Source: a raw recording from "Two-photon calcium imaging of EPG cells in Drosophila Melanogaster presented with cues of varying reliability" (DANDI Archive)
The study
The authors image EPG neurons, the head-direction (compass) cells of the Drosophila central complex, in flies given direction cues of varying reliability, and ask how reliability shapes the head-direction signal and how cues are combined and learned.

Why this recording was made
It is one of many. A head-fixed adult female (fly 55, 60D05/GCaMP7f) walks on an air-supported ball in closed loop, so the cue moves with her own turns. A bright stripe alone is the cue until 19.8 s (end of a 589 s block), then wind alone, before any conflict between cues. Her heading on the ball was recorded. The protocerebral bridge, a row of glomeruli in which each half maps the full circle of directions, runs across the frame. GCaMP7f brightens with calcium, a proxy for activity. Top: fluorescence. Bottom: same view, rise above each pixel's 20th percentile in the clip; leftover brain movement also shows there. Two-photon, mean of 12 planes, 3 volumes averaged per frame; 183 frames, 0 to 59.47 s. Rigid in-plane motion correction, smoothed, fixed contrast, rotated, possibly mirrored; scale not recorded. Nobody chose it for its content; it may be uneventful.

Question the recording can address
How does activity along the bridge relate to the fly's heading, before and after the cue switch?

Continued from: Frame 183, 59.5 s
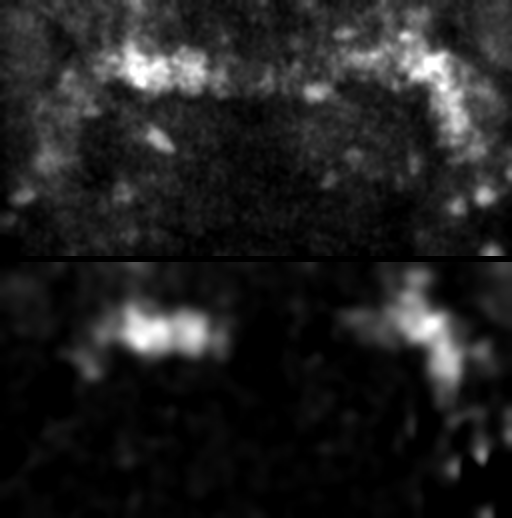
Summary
EPG neurons carry the fly's heading estimate as one bump on a ring, copied into both halves of the bridge. Recurrent excitation and inhibition are thought to sustain it, turning signals to rotate it and sensory cues to anchor it. Under the stripe, the bump crossed the map's seam (1.6 to 3.6 s) and weakened there (7.2 to 9.1 s) while the fly hardly turned, moved back, and re-formed near its starting site by 11.8 s as she began to turn. It then rotated with her turn until about 18.3 s and was strong at the switch (19.8 s). Afterwards it broadened, shifted back although she did not turn back (20.3 to 21.2 s), and refocused by 24.2 s. With wind alone it stayed nearly still until about 28 s, weakened, and drifted to the seam by 42.2 s, against the sense of her turn. It swung back as she turned again from 48.0 to 50.3 s, strengthened by 51.3 s, and held almost still to the end while she turned on. Both halves usually shifted together, as one bump should; only some shifts followed turns.

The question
The bump related to heading only partly under the stripe, and kept no fixed offset under wind. Her turns often moved it in one consistent sense, with the best agreement from 10.5 to 19.5 s. From 11.8 to 19.6 s she turned about 110 degrees and the bump about 155. Its offset still changed by about 100 degrees near 2 to 3 s with almost no turn, and had returned close to its starting value by 19.6 s, which suggests that the stripe restored it. Within about 3 s of the switch the offset had moved by some 80 degrees. Under wind, some turns moved the bump (23.5 to 24.2 s, 47 to 52 s), but it drifted opposite to a 65 degree turn (34.5 to 40.5 s) and barely moved during a turn of nearly 90 degrees (52.5 to 58.5 s). It sits at almost the same place at 24.2 and 59.5 s, although she turned through roughly 250 degrees between them. Heading is sampled every 1.5 s and there is one switch, so the loss of a stable offset cannot be credited to wind with certainty.

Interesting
1. The bump was faint on two visits to the map's seam (7.2 to 9.1 s and 45.7 s), one under each cue, and she was hardly turning both times. Two other flies also dimmed while their heading was fixed, so stillness is the likely cause. I am fairly confident, though forward speed is not given and some brain movement occurred. Test: compare amplitude with forward and turning speed, by bump phase, with a calcium-independent marker.

2. The flank nearest the former direction of travel stayed active for over 2 s after the switch, while she turned about 40 degrees, then cleared as she turned back (23.5 to 24.2 s). The network may loosen while inhibitory inputs are exchanged. I am fairly sure of the persistence, much less of the cause: of two other flies switched the same way, one broadened and one did not. Test: average bump width over many switches, matched for turning, and image ring neurons.

3. The bump can move without a turn (1.6 to 3.6 s) and stay while she turns (52.5 to 58.5 s). Its strength and coherence therefore do not show that it is accurate. I am confident of the mismatch, not of its source. Test: ask in many flies whether offset jumps occur more often under wind than stripe, and whether they follow weak or broad bumps.

